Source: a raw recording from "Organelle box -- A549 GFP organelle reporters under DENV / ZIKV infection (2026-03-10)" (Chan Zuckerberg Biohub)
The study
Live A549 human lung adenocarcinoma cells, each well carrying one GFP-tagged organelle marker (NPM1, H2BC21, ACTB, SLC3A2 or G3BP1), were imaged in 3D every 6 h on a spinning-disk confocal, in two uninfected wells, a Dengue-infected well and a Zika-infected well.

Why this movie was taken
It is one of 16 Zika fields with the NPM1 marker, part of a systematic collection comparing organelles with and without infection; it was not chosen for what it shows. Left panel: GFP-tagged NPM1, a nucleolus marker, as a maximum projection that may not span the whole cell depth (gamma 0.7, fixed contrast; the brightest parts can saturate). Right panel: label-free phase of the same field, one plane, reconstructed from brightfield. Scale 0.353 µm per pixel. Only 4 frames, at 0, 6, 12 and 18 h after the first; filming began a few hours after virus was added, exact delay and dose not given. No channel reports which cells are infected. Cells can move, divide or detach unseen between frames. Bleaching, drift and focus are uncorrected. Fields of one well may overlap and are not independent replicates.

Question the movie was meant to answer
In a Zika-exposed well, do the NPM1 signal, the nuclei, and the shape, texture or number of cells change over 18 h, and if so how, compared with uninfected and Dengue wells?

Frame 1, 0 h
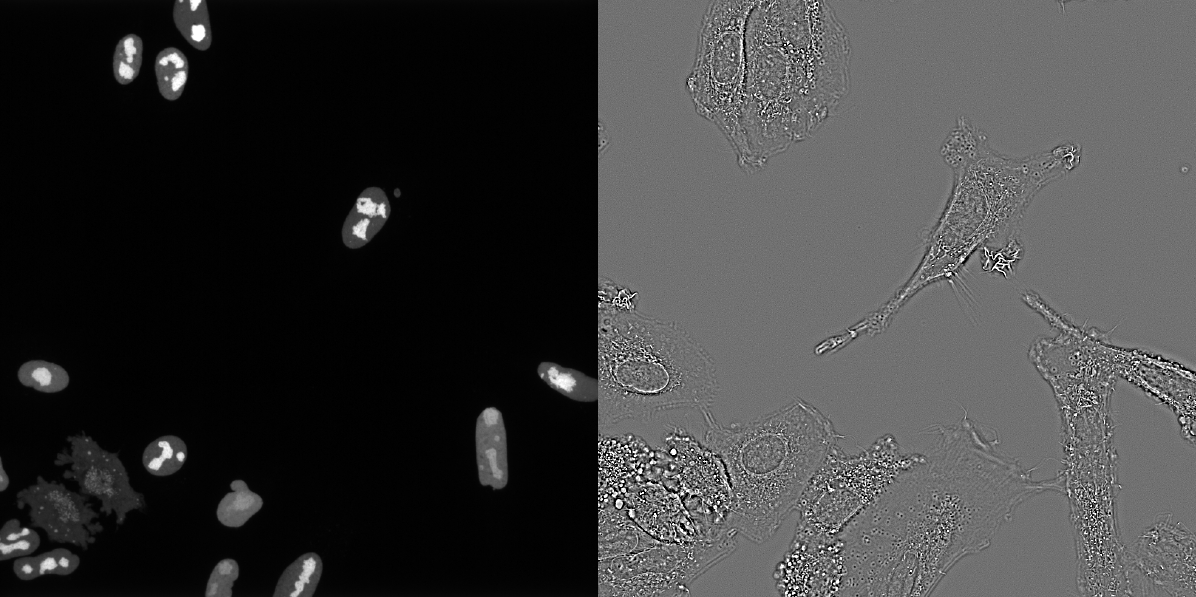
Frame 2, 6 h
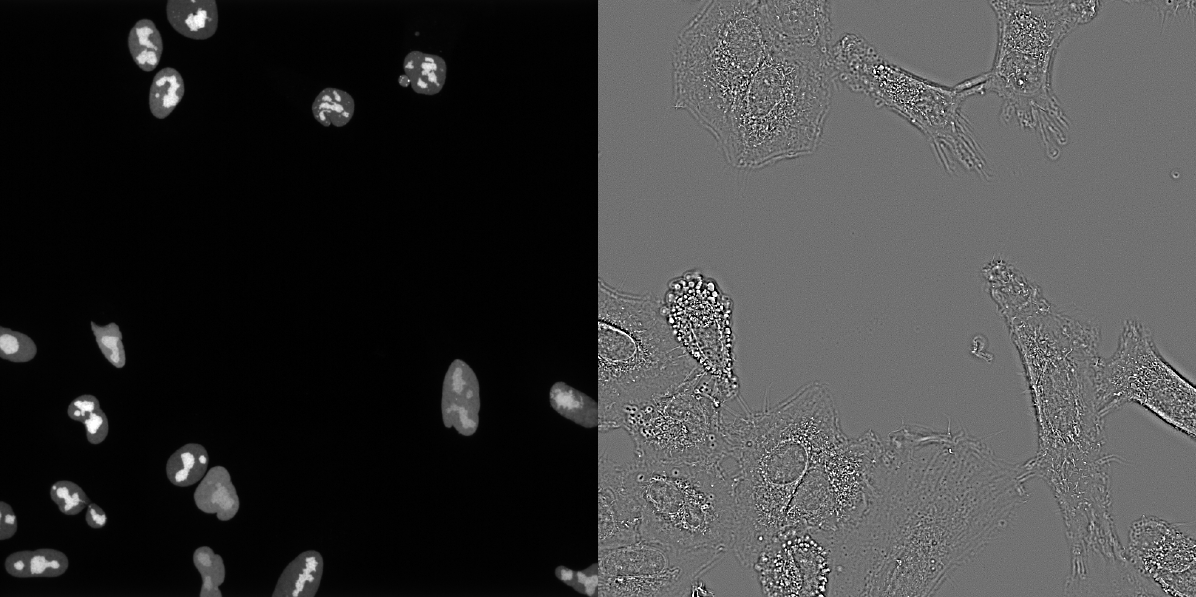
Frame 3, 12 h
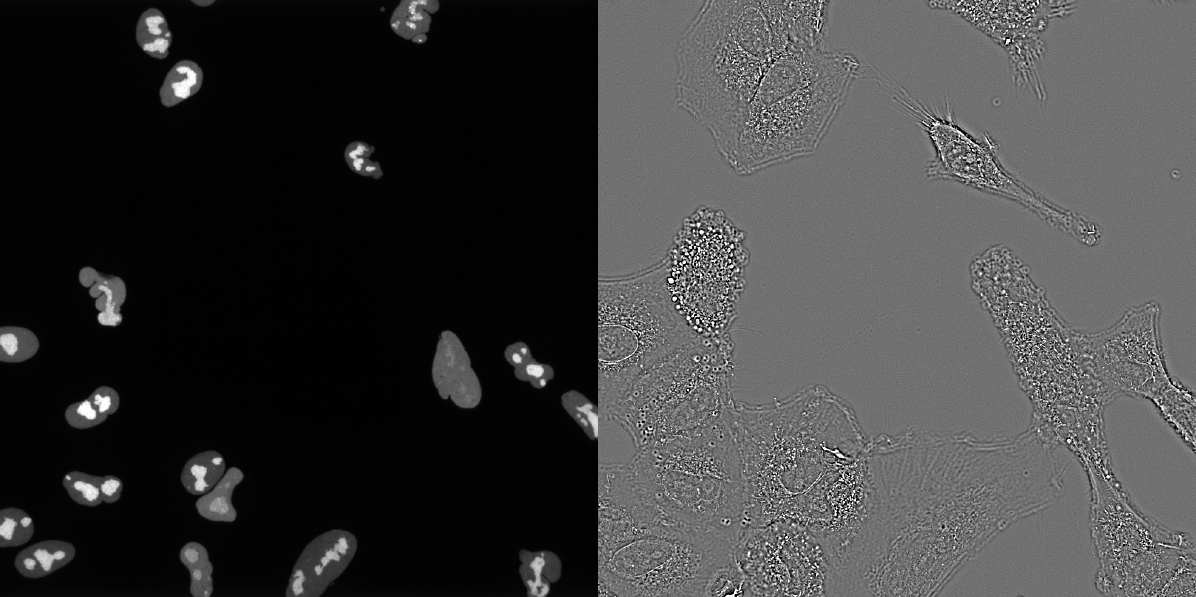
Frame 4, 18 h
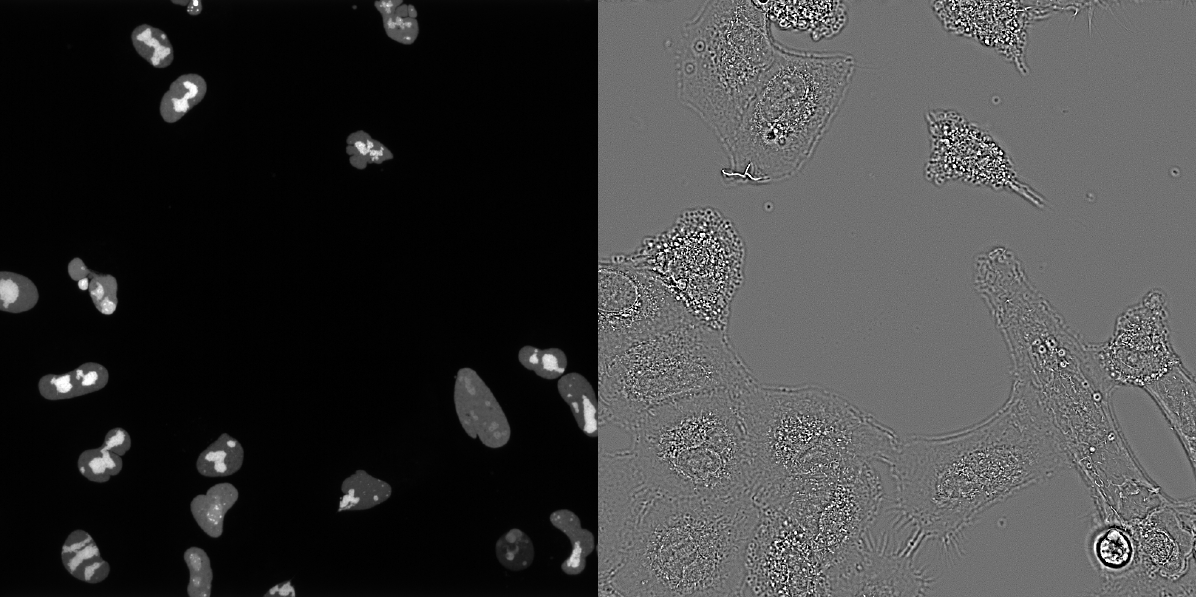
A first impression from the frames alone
One interphase nucleus loses nucleolar NPM1 to its nucleoplasm while enlarging, and its cell survives. Seen: a long nucleus with weak nucleoli at 0 and 6 h is nearly uniform at 12 and 18 h and is larger, while other nuclei stay sharply nucleolated. By the earlier measurements, its total signal is roughly kept. Established: NPM1 leaves nucleoli when rRNA synthesis or nucleolar scaffolding fails. Inference: the condensate dissolves slowly and steadily without death or entry into mitosis. Nuclear swelling could itself dilute NPM1, or both could follow from G2 arrest, senescence or infection. Prophase is unlikely because the state lasts at least 6 h.

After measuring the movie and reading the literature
One already faint nucleolus marker fades mid-movie
In a Zika-exposed well, one lung cell (1 of 14 weakly marked cells that could be followed) lost nearly all of its already weak nucleolar mark between 6 and 12 hours, regained a little as small spots by 18 hours and stayed intact, but nothing shows that this cell was infected and weakly marked cells are also present in uninfected wells.

No infection marker, DNA stain, second nucleolar marker or z-stack is available, so the cause of this event is untested. What is seen is one nucleus, out of 14 weakly nucleolar nuclei whose links I checked by eye (11 Zika, 1 Dengue, 2 uninfected).

Its notch and host cell identify it in every frame. After undoing the display gamma, nucleolar intensity relative to nucleoplasm was 1.77 and 1.71 at 0 and 6 h, then 1.32 and 1.41 at 12 and 18 h; nucleolar excess fell from 109 to 10.5 units, then rose to 25.7. A mask-free measure agrees (CV 0.30 to 0.115, then 0.156). This is a loss somewhere between 6 and 12 h with slight return as small round spots, not a slow and steady fade. Area rose from 295 to 373 µm², the projected sum fell 6%, edges stayed sharp and the cell stayed spread. Neighbours stayed bright in the same frames, which excludes bleaching or a poor frame.

The first reader missed that this nucleus was unusual from the start. Nucleolar contrast is bimodal: most nuclei lie near 4-6, a minority near 2. The minority occurs in Zika, Dengue and uninfected wells (58/236, 13/76 and 16/126 repeated detections), and 18 of 19 checked steps in other weak nuclei end weak. A reporter or clonal property is likely, but inferred. Weak nucleoli alone do not mark infection, although their higher frequency in the Zika fields is unexplained.

Within the class the collapse is unusual: x0.67, against no fall beyond x0.83 in 19 checked steps of 13 other nuclei. Controls say little, with only 3 followed nuclei. An 11% gain in area cannot readily explain a loss of about 90% of the excess, but a maximum projection of unknown depth cannot prove that NPM1 was conserved or exclude nucleoli partly out of range, and the nucleoplasm did not clearly rise. Prophase is unlikely because the state spans two frames 6 h apart without rounding.

The nearest result opened is live dispersal of NPM1-GFP into small round globules under CDK inhibition (PMC10723795); NPM1 dispersal is a hallmark of nucleolar stress (PMC5133708), and Zika infection reduces nucleolar NPM1 in neural progenitors (PMC5709411). The record has no paper. The event is one more case of a known kind, without an identified trigger.

Bright puncta in weak Zika nuclei at 12-18 h are a lead only: the score was not specific (uninfected 2 of 5 at 0-6 h, Dengue 5 of 10 at 12-18 h).

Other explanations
1. Zika-driven nucleolar stress (about 15%). For: Zika-exposed well; nucleolar NPM1 falls in Zika-infected rat neural progenitors (PMC5709411). Against: 1 of 11 followed weak Zika nuclei, no infection marker, weak class also in controls. The 0 of 2 followed uninfected nuclei neither supports nor excludes it.
2. G2/antephase, a long or aborted prophase (about 10%). For: large, growing nucleus, general dispersal. Against: state spans two frames 6 h apart, no rounding, smooth outline, slight return at 18 h; a mottled weak nucleus in ZIKV_6 at 12 h, probably prophase, looks different.
3. Flattening, dilution, or nucleoli outside the projected range (about 10%). For: area rises, z range is unknown and no z-stack is available. Against: area rises 11% while nucleolar excess falls about 90%; all nucleoli fade together; edge sharpness is kept.
4. Bleaching, saturation or a bad frame (about 2%). Against: neighbours unaffected, no saturation, sum kept. DENV_14 frame 2 is a dim frame and dims all nuclei together.
5. Wrong cell linked (about 3%). Against: notch, position and host cell continue.

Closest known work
Nearest: PMC10723795 (passages opened): live RPE1; CDK inhibitor flavopiridol disperses NPM1-GFP into many small round globules, with a rise in nucleoplasm; nucleolar disassembly (eGFP-nucleolin) reverses within 4-6 h of washout. Same: dispersal with small round remnants in a living cell. Differs: known drug trigger and clear nucleoplasm rise.
PMC5709411 (passages opened): Zika-infected rat neural progenitors, fixed and co-stained for Flavi-E; strain MR766 raised cells with no nucleolar NPM1 to 11%, and nucleoplasm-normalised nucleolar NPM1 fell about 40%. Same: nucleolar NPM1 loss in non-mitotic, non-apoptotic nuclei. Differs: identified infected cells, populations, neural cells, endogenous NPM1, fixed.
PMC5133708 (passages opened): NPM1 translocation to the nucleoplasm is a hallmark of nucleolar stress, imaged live; acute treatment, HeLa.
PMC10956046 (opened): ring-like NPM1 after ZNF692 loss; weakly relevant.
Left as new: one untreated-by-drug, Zika-exposed A549 cell showing it once, untested for infection.

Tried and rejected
Frame, focus, saturation and bleaching artefacts: rejected. Display-gamma illusion: rejected after linearising. The idea that weak nucleoli are in themselves a sign of Zika: rejected, since the class occurs in uninfected and Dengue fields from the first frame; a difference in frequency is not excluded. Automatic linking: image pairs showed that 13 of 35 steps are not safe, and the 'weak to strong' jumps are mislinks, merges or division-related. The lower-left neighbour was a merged mask; re-measured by hand it is 2.22 and 2.69 at 12 and 18 h. Phase: one plane did not resolve nucleoli in this nucleus, so persistence of the nucleolar body is not independently checked. Puncta as a Zika effect: not established.

